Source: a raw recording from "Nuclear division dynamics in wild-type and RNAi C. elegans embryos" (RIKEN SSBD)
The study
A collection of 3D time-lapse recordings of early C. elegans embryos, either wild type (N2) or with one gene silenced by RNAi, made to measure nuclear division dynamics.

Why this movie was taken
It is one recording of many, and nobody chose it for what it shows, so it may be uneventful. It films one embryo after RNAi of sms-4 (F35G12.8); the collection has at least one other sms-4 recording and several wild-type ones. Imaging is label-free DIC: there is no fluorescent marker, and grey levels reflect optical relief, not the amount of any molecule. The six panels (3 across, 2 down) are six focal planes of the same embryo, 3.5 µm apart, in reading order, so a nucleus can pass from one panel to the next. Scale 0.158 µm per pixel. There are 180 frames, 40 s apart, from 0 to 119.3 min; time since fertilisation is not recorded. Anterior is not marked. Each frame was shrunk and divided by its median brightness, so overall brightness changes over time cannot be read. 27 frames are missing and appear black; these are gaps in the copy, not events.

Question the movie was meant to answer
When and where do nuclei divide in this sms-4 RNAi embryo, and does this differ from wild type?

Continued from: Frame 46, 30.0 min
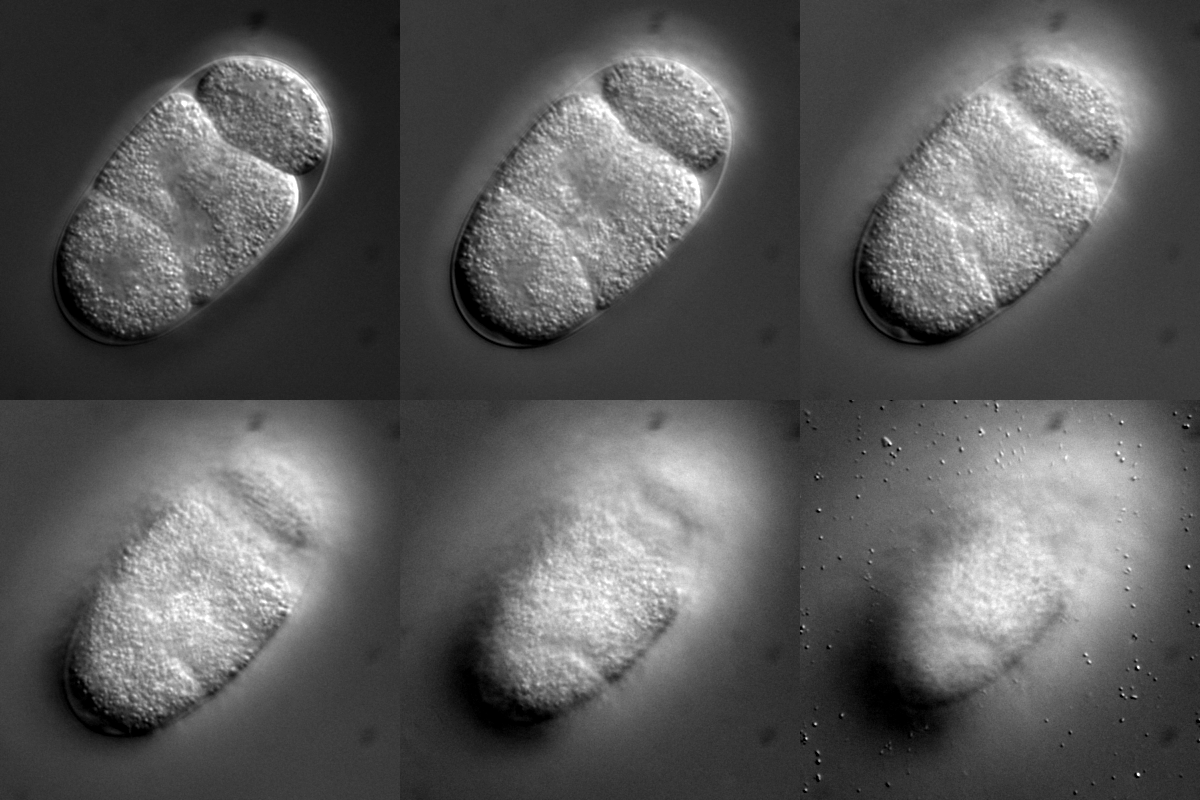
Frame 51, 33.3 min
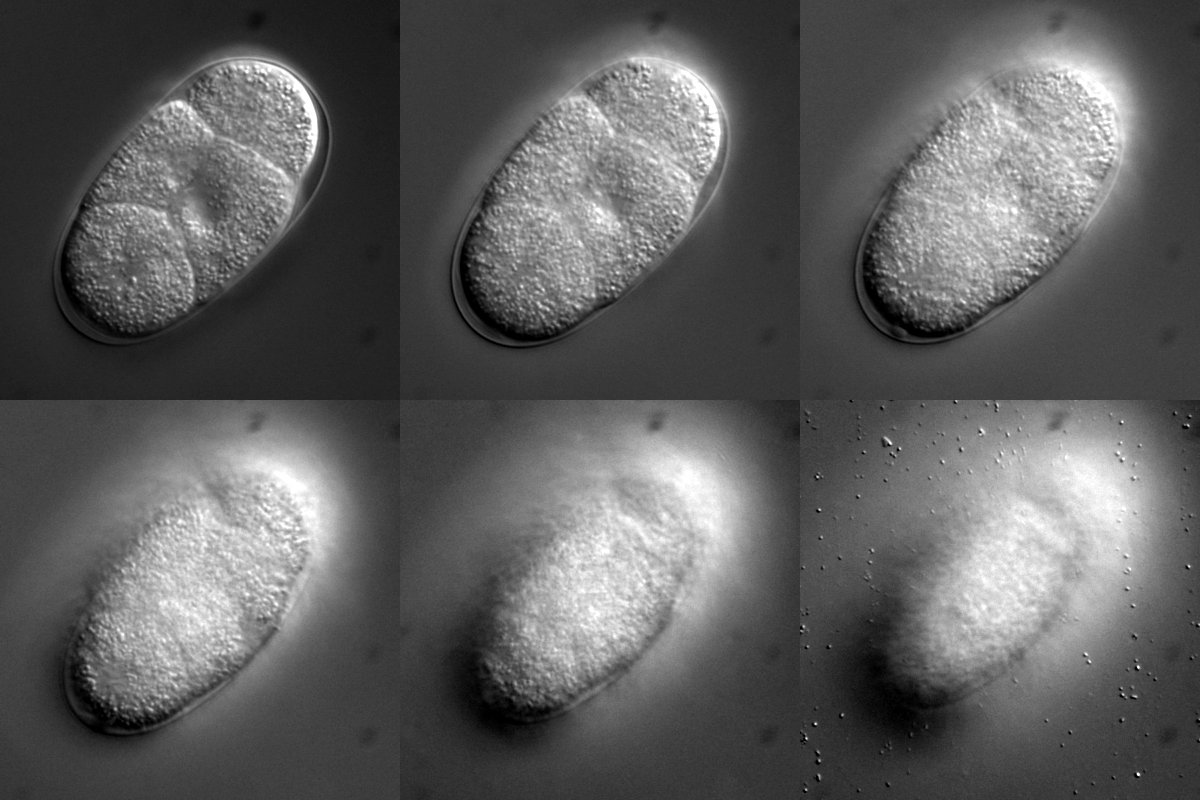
The four-cell embryo is compacting: after cytokinesis its rounded cells relax and spread against their neighbours. P2 changes most. It was a separate ball behind an open cleft, but between about 31 and 33 min the cleft closed, and P2 now lies flat along a continuous contact and reaches into deeper planes. P2's free surface drew about 2 µm from the shell. Falling cortical tension plus cadherin adhesion probably drives this; in normal embryos this contact also lets P2 signal to EMS. ABa keeps a domed boundary in the first plane, but that boundary faded from the third plane by 32.0 min, probably because the contact tilted.

A granule-poor zone has become more distinct in the middle of the ABp–EMS region, near its contact with ABa, but it has no crisp envelope. More than 6 min after AB furrowed, I see no clear daughter nuclei. They may be small or misshapen, as condensin loss could produce, or lie outside the imaged depth. The ABp–EMS boundary remains uncertain.

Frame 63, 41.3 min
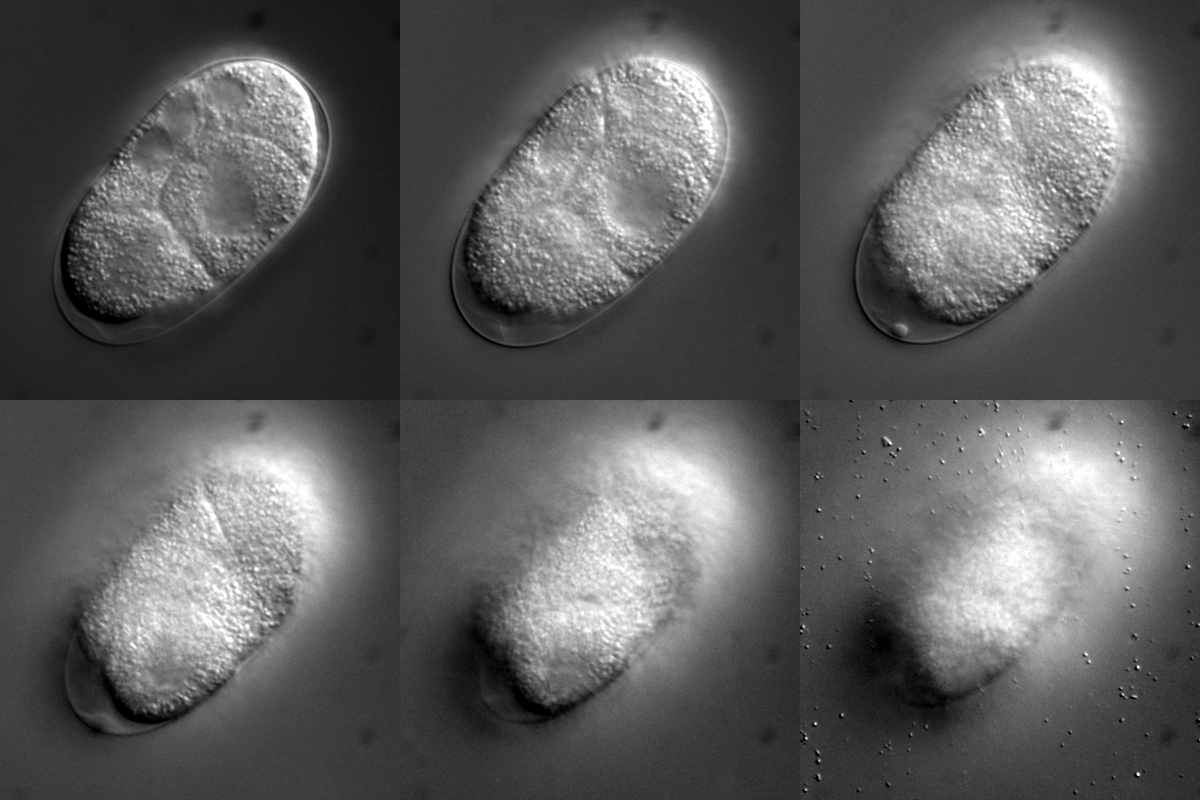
ABp and P2 have rebuilt nuclei, while ABa has abruptly changed shape. The granule-poor zone between the flank cells became ABp's nucleus, sharply outlined and about 9 µm wide by 40.0 min, some 14 min after AB furrowed; it had sharpened only from about 37 min. P2 showed one about 5–6 µm wide from 38.0 min. Both divisions therefore returned nuclei, though late, and DIC cannot show whether sisters share DNA equally. ABp's nucleus is now broader and softer, possibly early envelope breakdown.

Between 40.0 and 41.3 min, ABa withdrew about 5 µm from the anterior shell, re-exposing the probable polar body. Its boundary with EMS can no longer be followed, although ABp's own margin is now clear against both ABa and EMS. ABa may be rounding for mitosis, about 15 min after AB furrowed, which would also tilt that contact out of view; loss of the boundary cannot be excluded. EMS, on the flank opposite ABp, holds two small smooth patches that could be one lobed nucleus, two nuclear fragments, or vacuoles.

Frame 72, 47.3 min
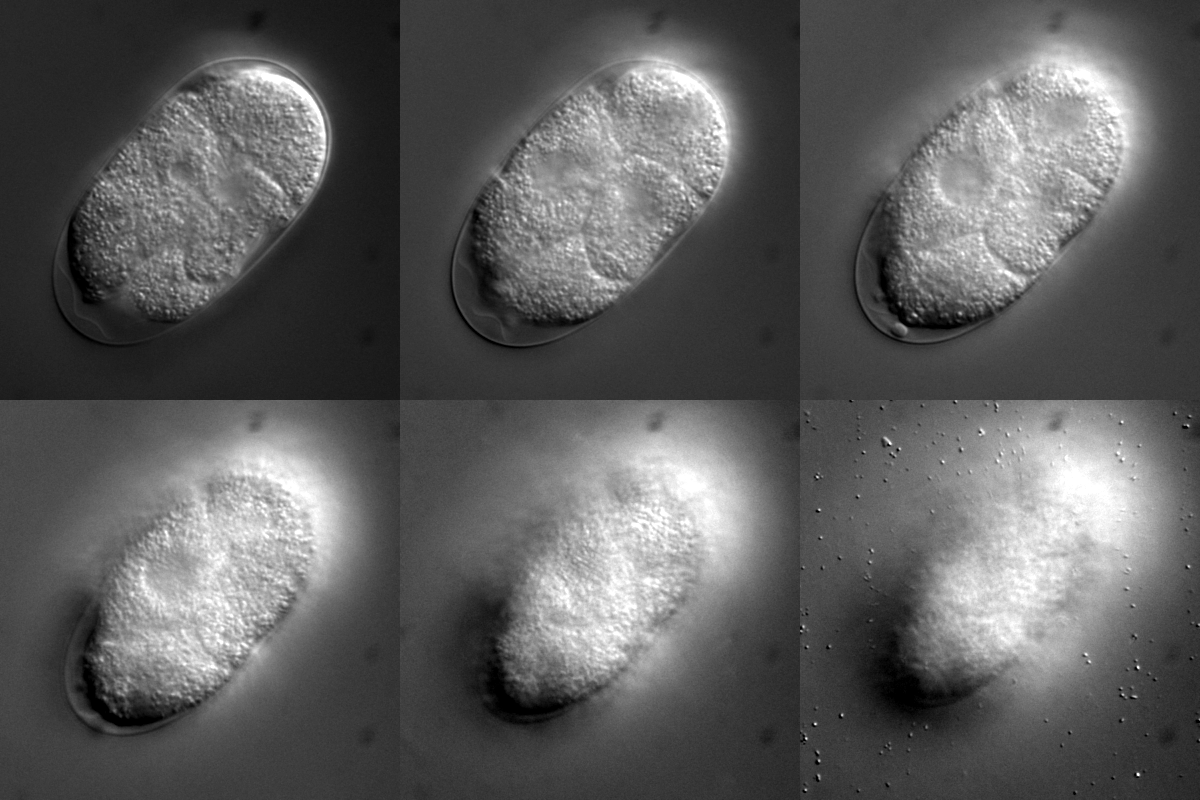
ABa has started cleaving, which supports the mitotic-rounding reading. At 42.7 min a notch opened at the anterior margin; by 44.0 min it was a deep cleft in the first two planes, separating a lobe beside EMS from a lobe beside ABp and running back to ABp's edge. This is probably ABa's furrow, about 17–18 min after AB's, against 13–14 min in wild-type recordings. ABp's large nucleus softened and lost its outline between about 42 and 46 min, so ABp entered mitosis at nearly the same time as its sister, as is normal, although its own furrow is not clear. By 47.3 min the anterior notch has mostly filled, so ABa's furrow may have finished and closed over or regressed. A protrusion that swelled near the polar body around 45 min and then shrank was probably a cortical bleb.

EMS remains in interphase on the opposite flank. Its patches have given way to one round nucleus, about 8–9 µm wide, in the third plane, and P2's nucleus now also appears there. Equal chromatin partition remains untested.

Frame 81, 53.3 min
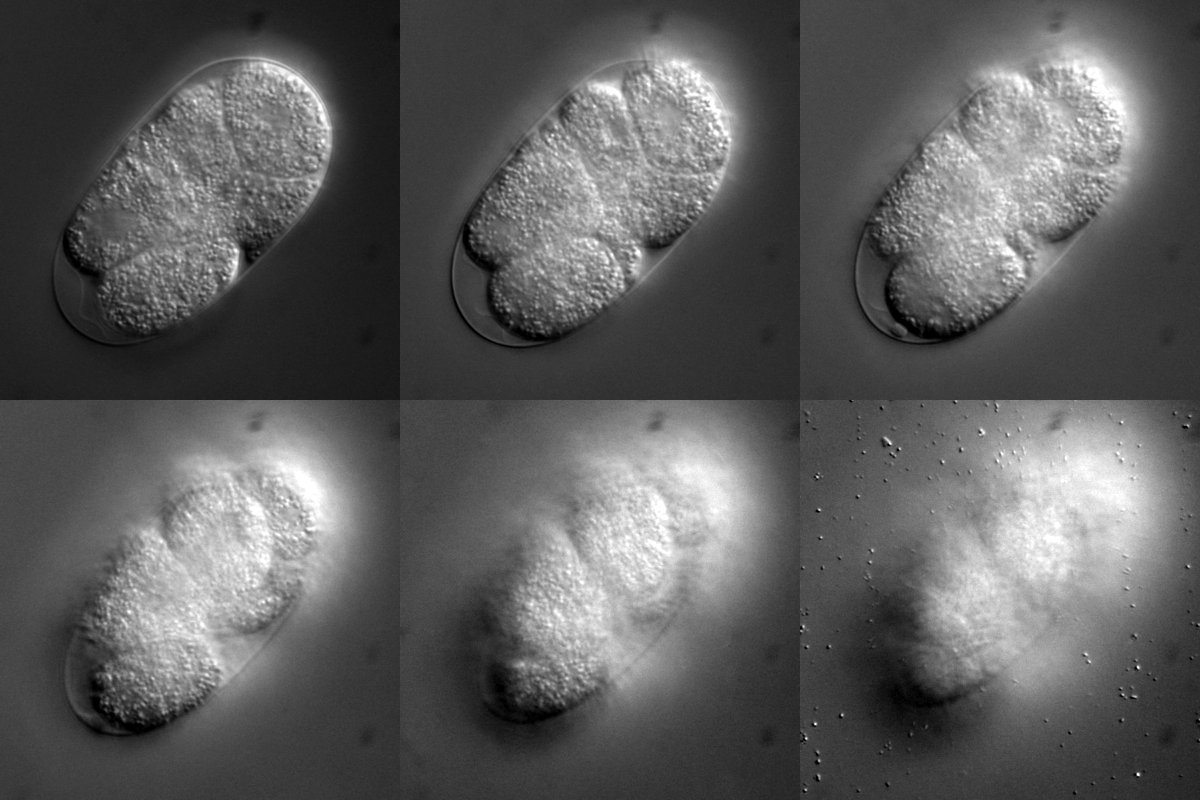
EMS has divided along the embryo's long axis, splitting into an anterior half and a rounder half beside P2, as EMS normally does to make its mesodermal and endodermal daughters (PMC11030239). Its nucleus was still clear at 48.0 min, then softened and left an elongated granule-poor zone by 50.7 min, consistent with envelope breakdown and spindle elongation. At 52.0 min the cell reached back along the shell; by 53.3 min a deep cleft cut it in several planes, so ingression was fast.

This furrow trails ABa's cleft of 44 min by about 9 min, whereas EMS follows the AB daughters by only 4–5 min in wild-type recordings. Unresolved chromatin may have delayed EMS. The anterior cleft has reopened beside a rounded lobe, arguing against lasting regression there. However, no boundary separates the other anterior lobe from EMS's anterior half, so one ABa daughter cannot be accounted for; a tilted contact or an incomplete separation would fit.

Posteriorly, P2's contact with ABp, hard to see at 49–51 min, became sharp at 52.0 min, more probably a tilt back into view than a new division. Equal chromatin partition remains untested.

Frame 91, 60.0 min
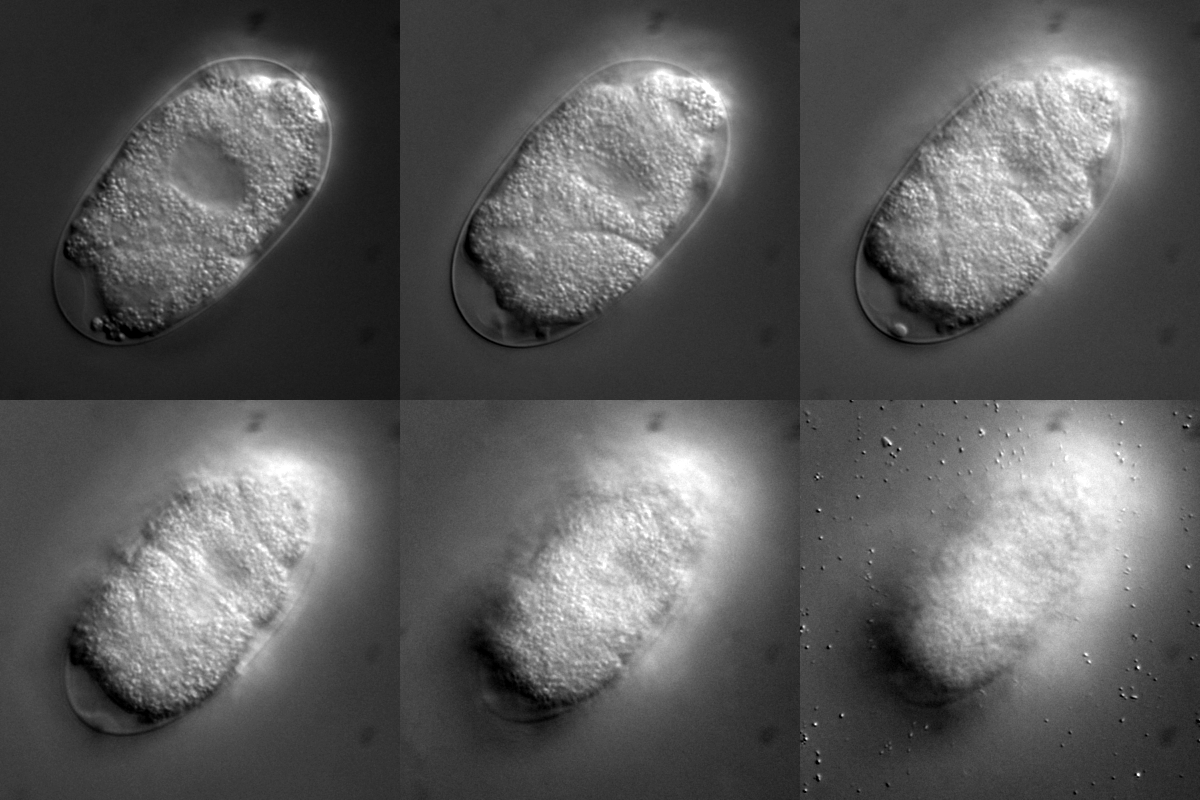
The embryo has left its burst of cleavage and returned to interphase: cells relax against one another while at least one rebuilds a nucleus. The deep clefts of 53.3 min shallowed by 56.7 min and were mostly gone by 58.0 min, probably through falling cortical tension and adhesion. A rounded posterior cell stood out at 55.3 min, then flattened, though its contact remained visible in the fourth plane at 58.7 min.

A granule-poor nucleus appeared mid-embryo at 56.7 min and is now sharply outlined and about 11–12 µm wide, larger than the 8–9 µm nuclei at 40–48 min. Normally nuclei shrink as cells cleave, and most measure about 6–9 µm at comparable stages of wild-type recordings, so this one may hold excess, unsegregated DNA, as condensin loss could produce. DIC cannot measure ploidy, and a large cytoplasm would also enlarge it. No clear boundary surrounds it in the first plane, so furrow regression or cell fusion is possible, although tilted contacts could be hidden. The anterior cell's boundary survives partly in the second plane.

The anterior cortex has drawn back from the shell and turned ragged, perhaps from contraction and blebbing.

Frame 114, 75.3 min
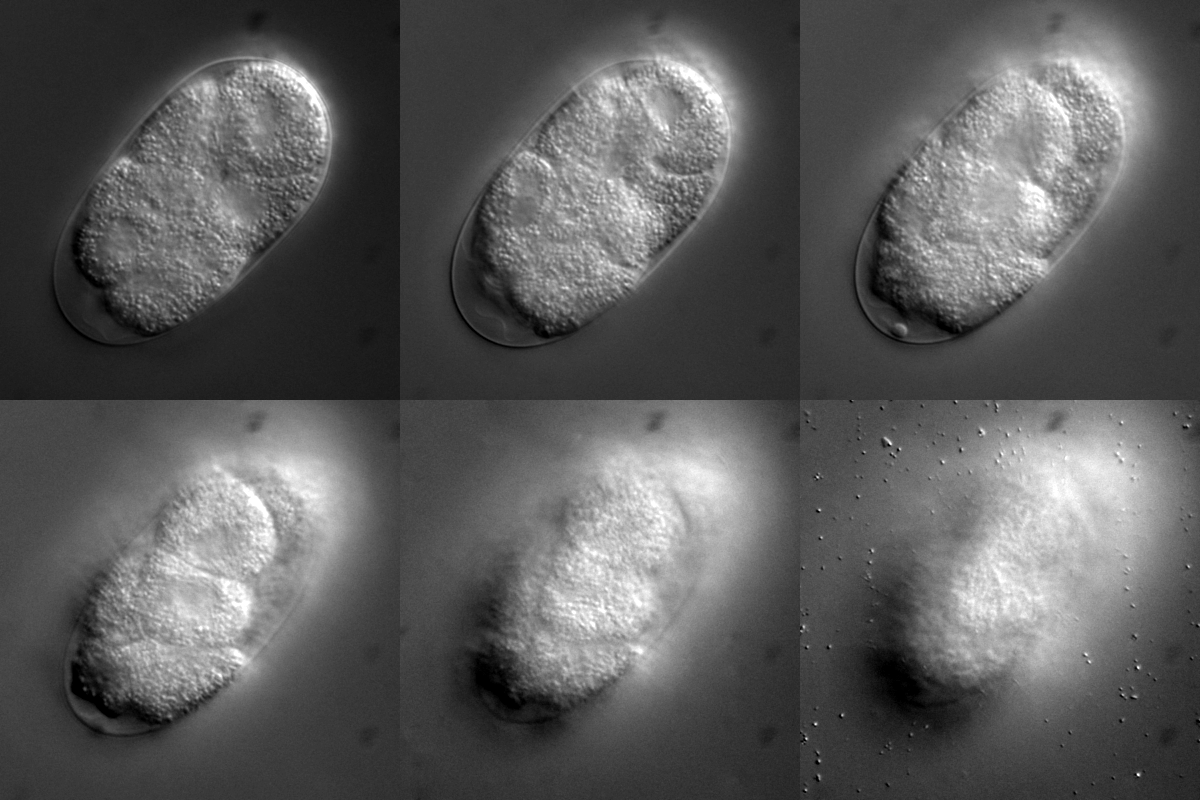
The embryo has gone through another round of cleavage and is settling into interphase. The large mid-embryo nucleus had lost its sharp outline by 62.6 min, leaving a streaky, elongated granule-poor zone that suggests envelope breakdown and a spindle. By 68.0 min cells had rounded up, with a deep side cleft, and at 70.0 min clefts separated several lobes, including a small anterior cell with its own nucleus. These clefts have since mostly closed, again by relaxation and adhesion.

Sharp contacts now subdivide the posterior half, and a domed cell, a middle cell and an anterior cell lie in sequence in the fourth plane. This weakens the earlier suggestion of one large fused cell, at least as a lasting state. Several cells contain clear zones, some probably re-formed nuclei.

I can distinguish only about six or seven large cells, fewer than I would expect in wild type about an hour after first cleavage. Failed or slowed divisions could explain this, but unresolved deep cells prevent a reliable count.

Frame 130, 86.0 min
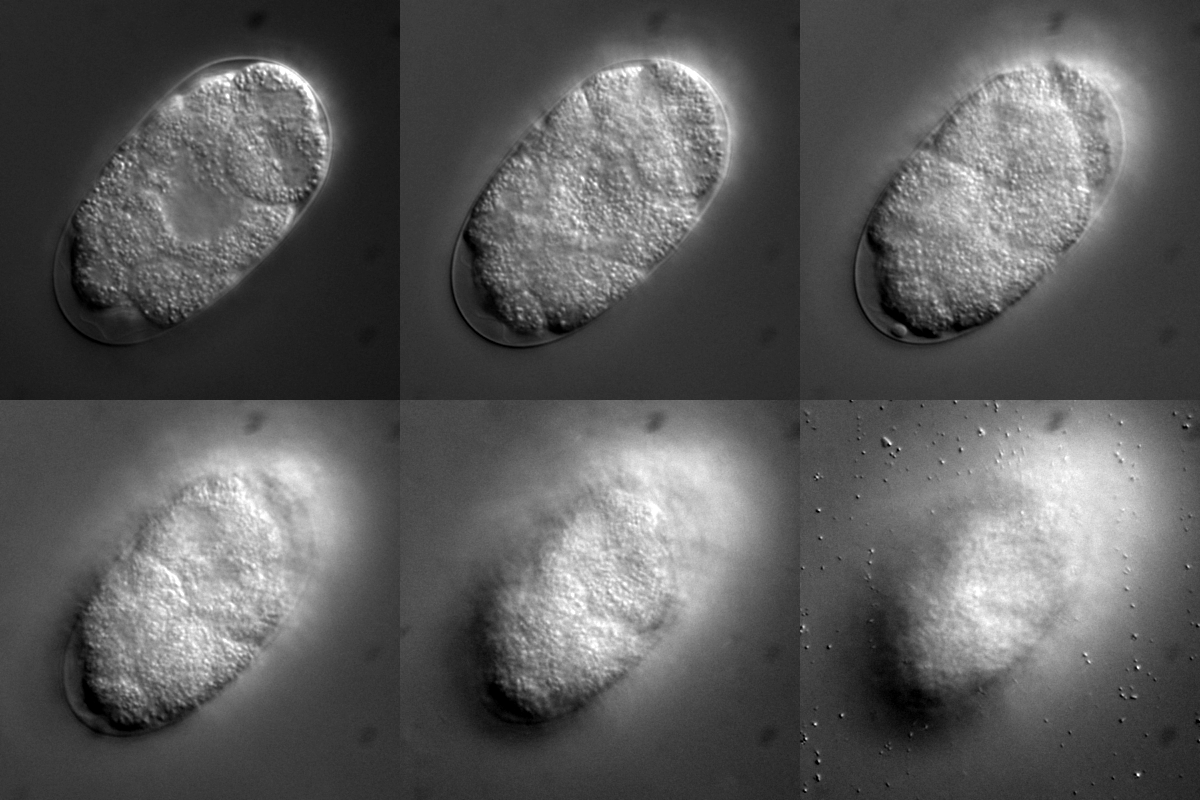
At least one cell has rebuilt a very large, misshapen nucleus after another bout of cell shape change. Around 78–81 min the mid-embryo notches deepened, and the anterior, middle and domed cells lost their clear sequence in the fourth plane. The anterior cytoplasm then filled much of the gap under the shell by 82.6 min and drew back again, ragged, by 86 min. This could be attempted cleavage or cells shifting in depth; I cannot follow a furrow to completion.

Meanwhile a granule-poor zone beside the posterior cell's contact, about 8 µm wide at 80.6 min, grew steadily to about 11–12 µm and became angular. Its swelling suggests a nucleus importing protein in interphase, and its shape could reflect unsegregated chromatin or several merged nuclei. That would fit condensin loss, but neighbouring nuclei overlapping in depth could look similar.

The posterior cell stayed sharply outlined, with no visible division. Fewer boundaries are now clear, so the furrow-failure reading regains some weight, though tilted contacts still prevent a reliable count.

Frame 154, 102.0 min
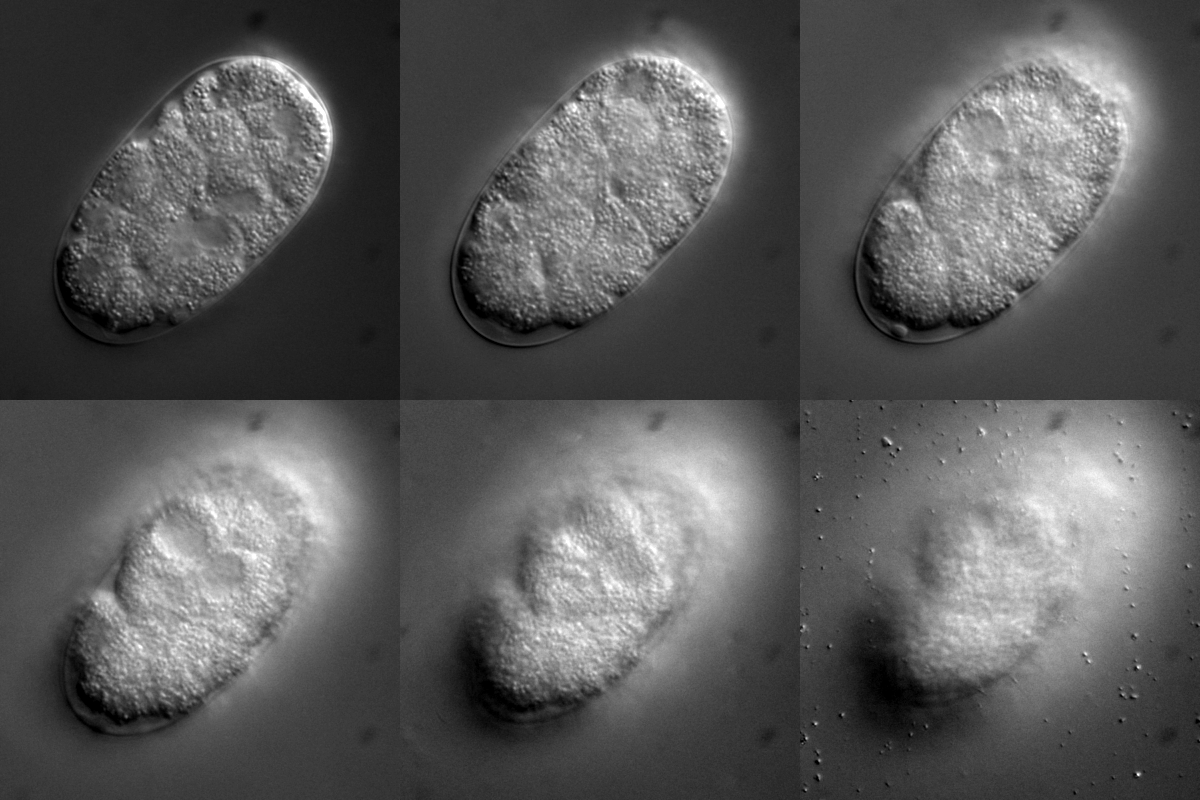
The embryo has completed another asynchronous round of division-like activity and is rebuilding several smaller nuclei. The very large nucleus first rounded into a sharp disc, about 12 µm wide at 88.6 min, which favours one oversized nucleus over neighbours overlapping in depth. By 91.3 min it had lost that outline in the first plane, leaving streaky clear zones, and by 94.0 min a deep flank cleft had opened beside it. This sequence fits envelope breakdown followed by furrowing. The cleft had largely closed by 96.6 min.

Several separate granule-poor zones now occupy the first plane, and deeper planes hold distinct nuclei, one about 7–8 µm wide. Two mid-embryo patches lie almost touching, perhaps poorly separated sisters, as after first cleavage; unrelated neighbours could look alike. The posterior cell's single outline disappeared between 91 and 94 min, and two clear zones now lie there, so it probably divided too.

Cleavage continues elsewhere: since 99.3 min a notch has deepened on the opposite flank. More nuclei and boundaries weaken lasting furrow failure, but unequal chromatin partition remains possible.

